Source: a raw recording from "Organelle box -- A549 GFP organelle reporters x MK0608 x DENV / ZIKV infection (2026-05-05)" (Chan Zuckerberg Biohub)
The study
Live A549 human lung adenocarcinoma cells, each well with one GFP organelle marker and one mCherry virus reporter, are imaged with or without dengue (DENV) or Zika (ZIKV) virus, in MK-0608 (an inhibitor of viral genome replication) or its solvent DMSO.

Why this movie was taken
It is one of 16 fields of an uninfected well in 30 µM MK-0608, a drug-only control; uninfected DMSO fields (well C2) are the vehicle comparison. Top left: GFP-TOMM20 (mitochondrial outer membrane), maximum projection that may not span the whole cell depth. Top right: label-free phase, one plane. Bottom left: mCherry pAL40, a DENV infection sensor; from general knowledge, such sensors are anchored in the endoplasmic reticulum and enter the nucleus once cut by the viral protease. Bottom right: merge, GFP green, mCherry magenta. Spinning-disk confocal, 0.353 µm per pixel; 4 frames at 0, 6, 12 and 18 h after the first. Time of drug addition is not stated. Cells may move, divide or detach unseen between frames. Contrast is fixed, gamma 0.7; bright parts can saturate; bleaching, drift and focus are uncorrected. Fields of one well may overlap and are not independent replicates.

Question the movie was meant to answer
Without virus, do the mitochondrial network, the sensor's distribution and the cells change over 18 h in MK-0608, and if so how?

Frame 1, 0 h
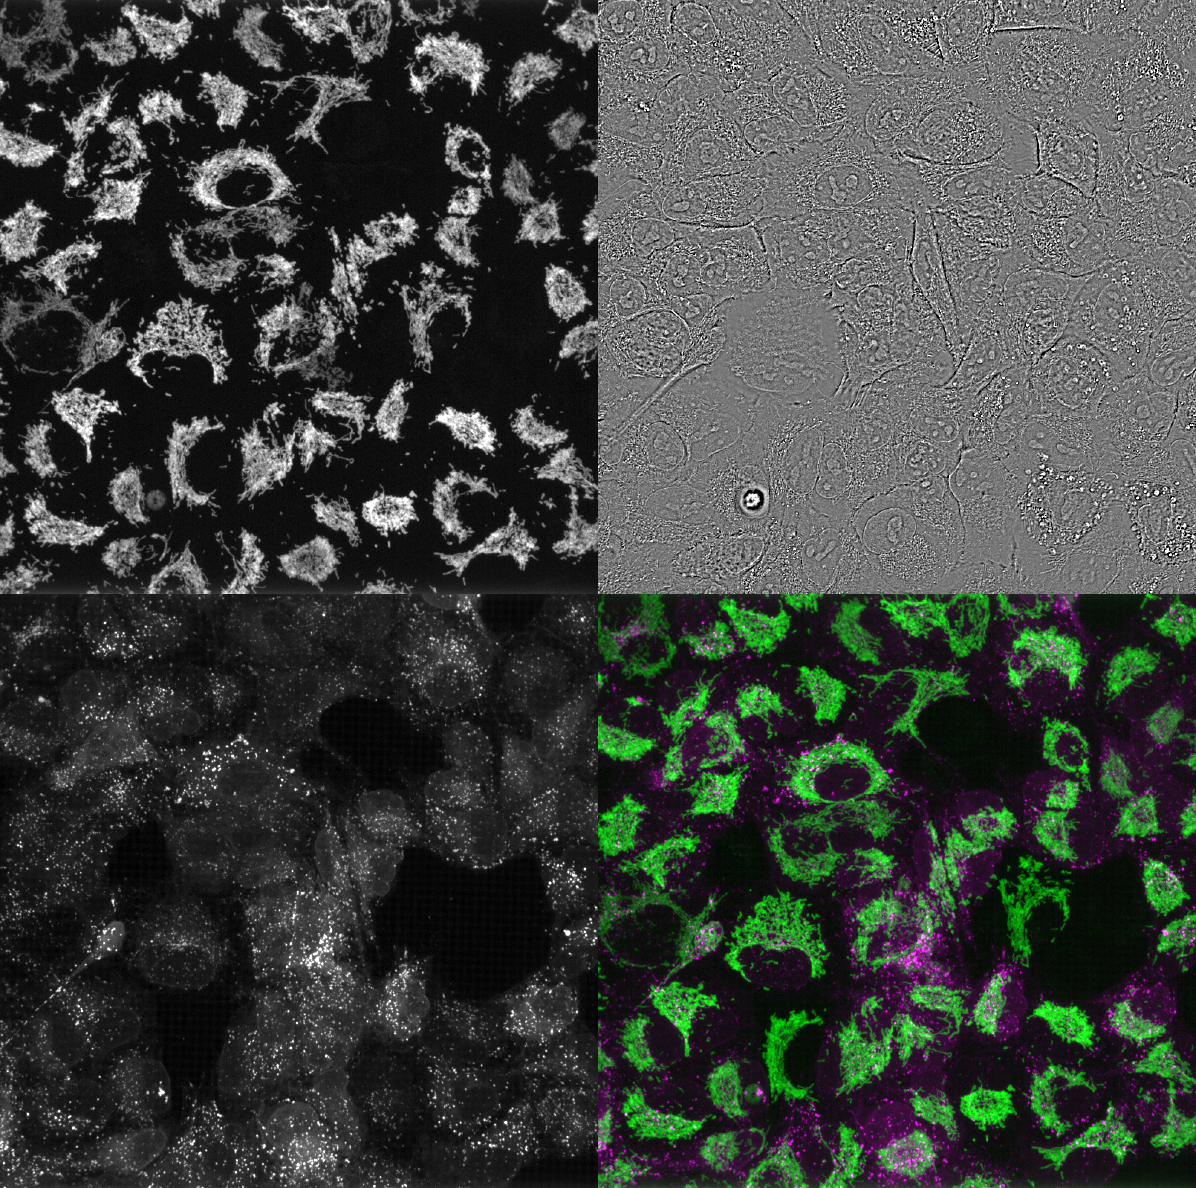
These A549 cells form a nearly confluent epithelial sheet. Their mitochondria normally fuse, divide and travel along microtubules, and GFP-TOMM20 on the outer membrane reports their shape and position but not respiration. The sensor should stay anchored in the ER unless dengue protease cuts it, so with no virus here its mCherry should remain outside nuclei. MK-0608 is a nucleoside analogue that, once phosphorylated, blocks viral RNA synthesis. Some related ribonucleosides also inhibit mitochondrial RNA polymerase, so this well asks whether the drug alone disturbs host cells.

At this first time point the population looks largely healthy. Most cells keep dense, tubular mitochondria beside the nucleus, often as a one-sided cap and sometimes as a full ring, with few short pieces scattered outward. Phase shows spread cells with intact nuclei and nucleoli; two neighbours are packed with granules, possibly lipid droplets or vesicles, and one small refractile body is probably a dying cell or its remains. The sensor is diffuse with many bright puncta, perhaps mCherry accumulated in lysosomes, and shows no widespread nuclear concentration. Several cells with clear mitochondria lack sensor signal, so expression is uneven and they cannot report cleavage. With prior drug exposure unknown, this is a reference point, not necessarily an untreated state.

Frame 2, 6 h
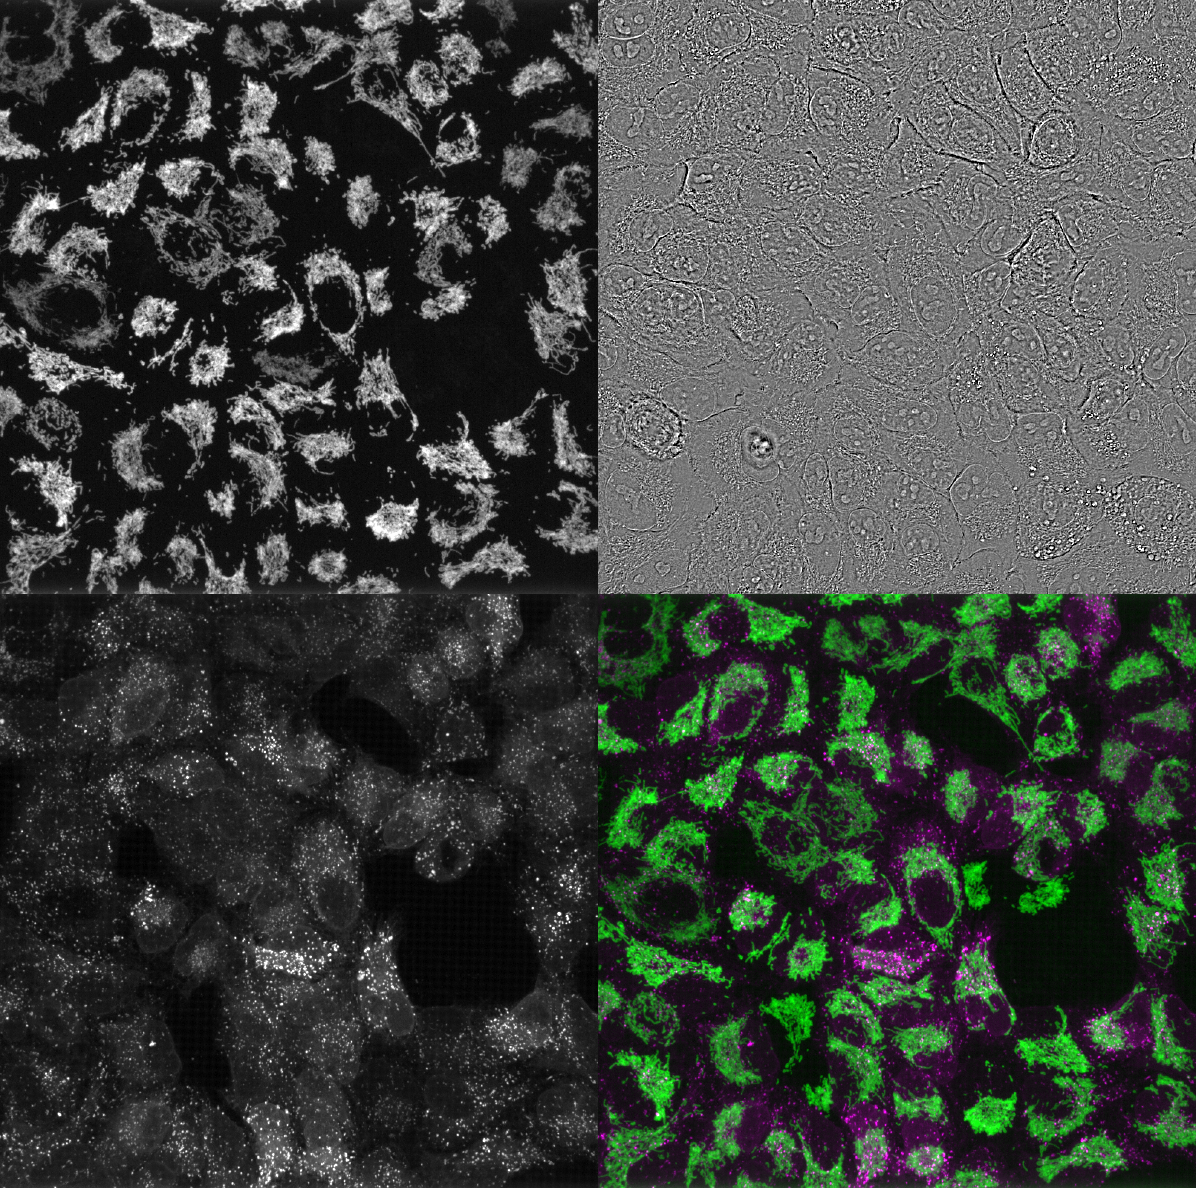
Over these 6 h the cells keep moving and probably dividing, with no sign that the drug is damaging their mitochondria. The clearest case is a cell bordering the large sensor-free patch, probably in metaphase: its sensor is excluded from a dark centre, its mitochondria curve around that space and phase shows a bar there, as expected when a spindle keeps organelles out. Two large cells have also each given way to a compact pair. One was smooth in phase, probably domed above the focal plane, with a broad mitochondrial fan around its nucleus; a few tubules lie between its smaller successors. The other had a wide mitochondrial cap, and two small cells with compact, ring-like mitochondria occupy its place. Both pairs are probably daughters, though the divisions went unseen and immigration is possible. Another cell is now rounded with short mitochondria dispersed around it. That fits early mitosis, when mitotic kinases drive mitochondrial fission in other cells (PMC8595210), although stress could also cause rounding.

Elsewhere the mitochondria remain tubular caps and rings. Their rearrangement fits cell migration and organelle transport rather than network-wide fragmentation. The sensor is still diffuse and punctate and often outlines nuclei as a thin rim, as an ER-anchored protein would, without widespread nuclear accumulation. Puncta are dense in a few cells but slightly fewer overall. The sensor-dark areas persist, yet phase shows cells there, so these are probably non-expressing cells rather than holes. Both granule-filled cells apparently survive.

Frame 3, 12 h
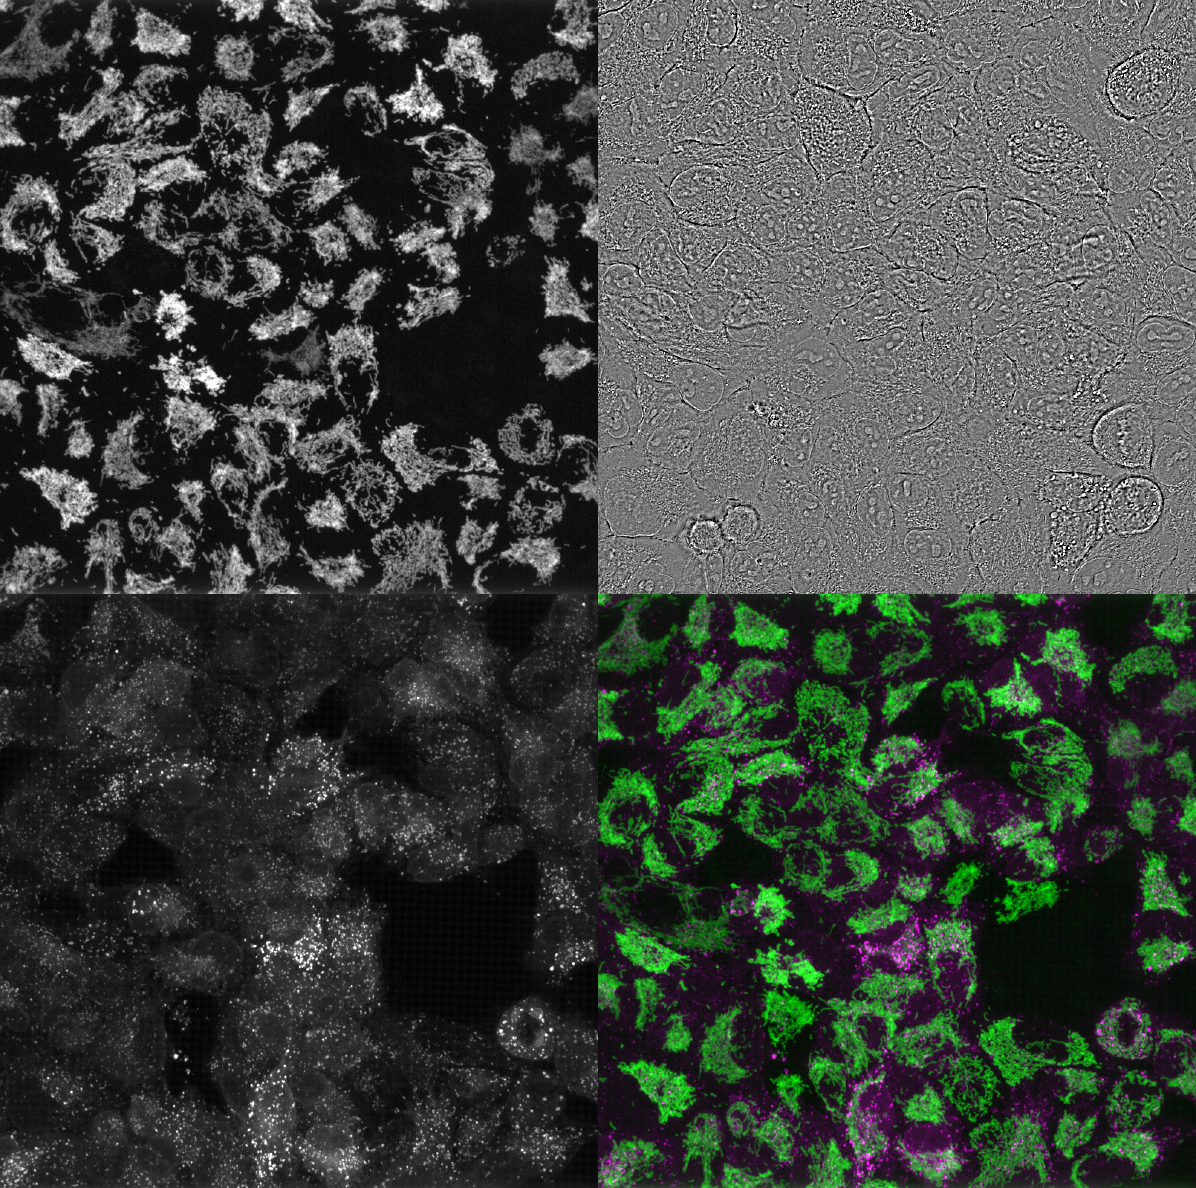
The sheet is still cycling in MK-0608. One cell has rounded up with a central bar in phase, probably a metaphase plate, and its mitochondria and sensor form rings around the cleared centre, as expected when a spindle excludes organelles. The metaphase-like cell of 6 h is no longer round, with flattened cells in its place. Elsewhere, two small round cells touch, probably new daughters. The cell that was rounded at 6 h has been replaced by two flattened neighbours with compact mitochondria, which favours mitosis over lethal stress, though its division was unseen. Of the two granule-filled cells, one has rounded with short, scattered mitochondria, probably in early mitosis, and the other has given way to two smaller granule-filled cells, probably its daughters. Their granule load has evidently not blocked the cell cycle. The pair that replaced the wide-capped cell has flattened, and phase and sensor rims outline nuclei with several lobes; some cells already had lobed nuclei at 0 h.

Most mitochondria stay tubular, but the two probable sisters from the fan-shaped cell now have the brightest mitochondria in the field, in thick clumps and short pieces where they had finer compact networks; saturation hides some of their detail. This may be local fragmentation or swelling from stress; two cells cannot implicate the drug. The refractile body is now scattered granular debris, with sensor-bright puncta on or inside a non-expressing cell, perhaps being engulfed. The sensor still shows no widespread nuclear accumulation. Its bright puncta are about a fifth fewer than at 0 h while the diffuse signal holds.

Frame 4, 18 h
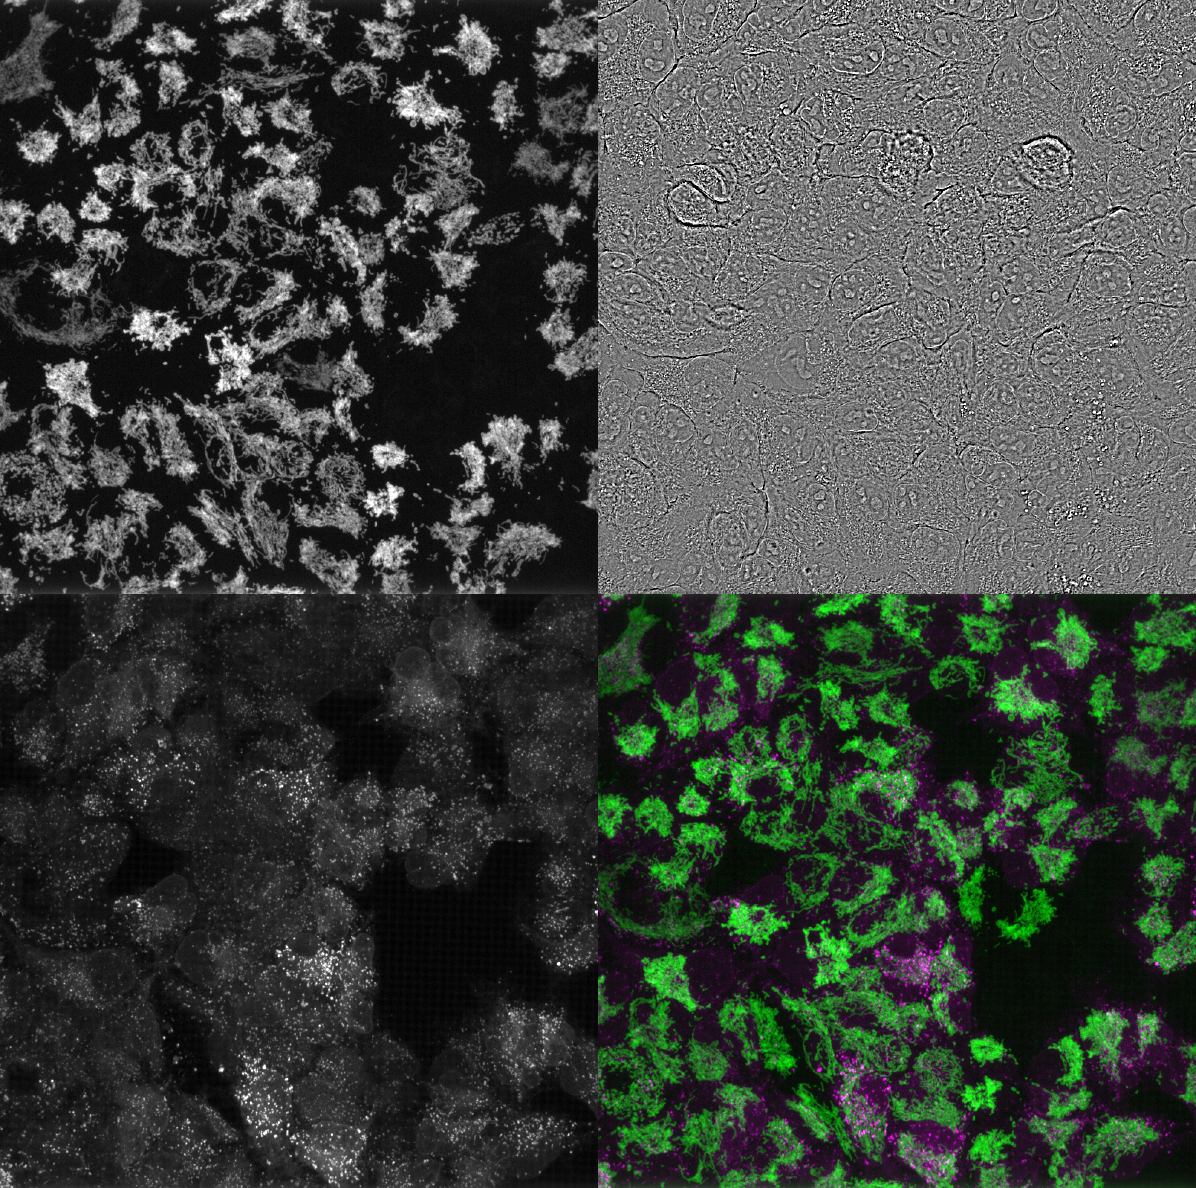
The sheet ends 18 h in MK-0608 still remodelling, without a network-wide mitochondrial collapse. The cell with the probable metaphase plate is no longer round; flattened cells with compact mitochondria and punctate sensor occupy its place, so it probably completed division, though that went unseen. The small round pair has also flattened, as daughters would. Elsewhere, two smooth, adjoining cells replace one domed cell and may be new daughters. Flatter cells now share the granules where the granule-filled cells were, and none there is rounded, as expected if the granules were divided among progeny.

The two cells with clumped mitochondria apparently survive: they have moved apart, from roughly 21 to 28 µm between centres, and their still-bright mitochondria are more spread, with short thick tubules and open loops. That favours local, partly reversible remodelling over progressive failure. One narrow cell beside the sensor-free patch has short, separated mitochondria, as a cell there did at 12 h, but most keep tubules. Far from the original granule-filled pair, another granule-rich cell has become compact and refractile. It may be stressed or rounding for division, and long tubules still lie at its position.

The sensor stays diffuse and punctate, without widespread nuclear accumulation. Its bright puncta are now about a third fewer than at 0 h while the diffuse signal is unchanged, so the puncta are turning over or bleaching faster than they are refilled. Some remain over the non-expressing cell beside the former debris. Any subtle drug effect on mitochondria or growth still needs the DMSO fields.

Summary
A549 cells form an epithelial sheet in which each cell reshapes its mitochondria as it moves, spreads and divides. The uncut sensor should stay in the ER, outside nuclei, because no dengue protease is present. At 0 h, most cells held tubular mitochondria as caps or rings beside the nucleus, and the sensor was diffuse with puncta. By 6 h, one cell was probably in metaphase, another had rounded up, and two large cells, one with a broad mitochondrial fan, had each given way to a compact pair. At 12 h, a second cell was probably in metaphase, its mitochondria and sensor excluded from the spindle, a small round pair looked newly divided, and the two granule-filled cells seemed to be dividing or divided. The two probable daughters of the fan-shaped cell now had bright, clumped mitochondria. By 18 h, the metaphase cell and round pair had apparently flattened, and the clumped mitochondria had partly opened into thick tubules and loops. The sheet stayed covered, with little sign of death beyond one refractile body breaking into debris.

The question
The movie answers this partly. Cells rearranged, and some probably divided in the drug (6, 12 and 18 h); the area covered by TOMM20 rose from about 29 to 33% of the field. Mitochondria changed cell by cell, with compaction, spreading and local clumping (12 and 18 h), but most remained tubular and no network-wide collapse appeared. The sensor showed no widespread nuclear accumulation in any frame. Its bright puncta fell by about a third while the diffuse signal stayed level.

Three DMSO fields also showed tubular caps, mitotic-looking rounded cells, granule-filled cells, and examples of bright clumped mitochondria and lobed nuclei. Their bright puncta fell too, by 9 to 52% in number and about half or more per area of sensor-expressing cells, so none of these features is specific to MK-0608. TOMM20-covered area rose more in DMSO (38 to 76%) than in this field and two others of the drug well (6 to 27%). Because the DMSO fields began sparser, with open gaps, crowding could explain this, and slower growth in the drug remains possible. Non-expressing cells cannot report, and dim nuclear signal could be missed. Six-hour gaps hide divisions and deaths. One well per condition, an unstated time of drug addition and no respiration measurement leave subtle effects open; bleaching may contribute to the puncta loss.

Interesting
1. Probable sister cells share a mitochondrial state. The pair replacing the fan-shaped cell at 6 h both clump at 12 h and partly reopen at 18 h. They may have inherited stress or marker level, or share local conditions. Confidence is moderate for the shared change and low for its cause; similar clumps occur in DMSO. Frequent imaging with lineage tracking and a membrane-potential dye, in drug and DMSO, would test this.

2. The two reporters can be lost separately. Phase shows cells throughout the large sensor-dark patch. Most lack visible TOMM20, yet one inside it at 0 h has a clear mitochondrial cap, and TOMM20 remains at the patch edge through 18 h. A smaller sensor-dark area is full of TOMM20-positive mitochondria, and others lack both. The patch's persistence suggests clonal silencing or untransduced cells; I am confident of the patterns, less of their origin. Sorting each class and sequencing the reporter loci would distinguish these, and infecting them would show whether infection goes unreported.

3. A non-expressing cell may engulf a dead neighbour. The refractile body (0–6 h), with sensor-bright spots at its position, becomes debris by 12 h, and sensor-bright puncta remain in that dark area at 18 h. Overlying debris is equally possible. Confocal stacks with a lysosome dye would decide.

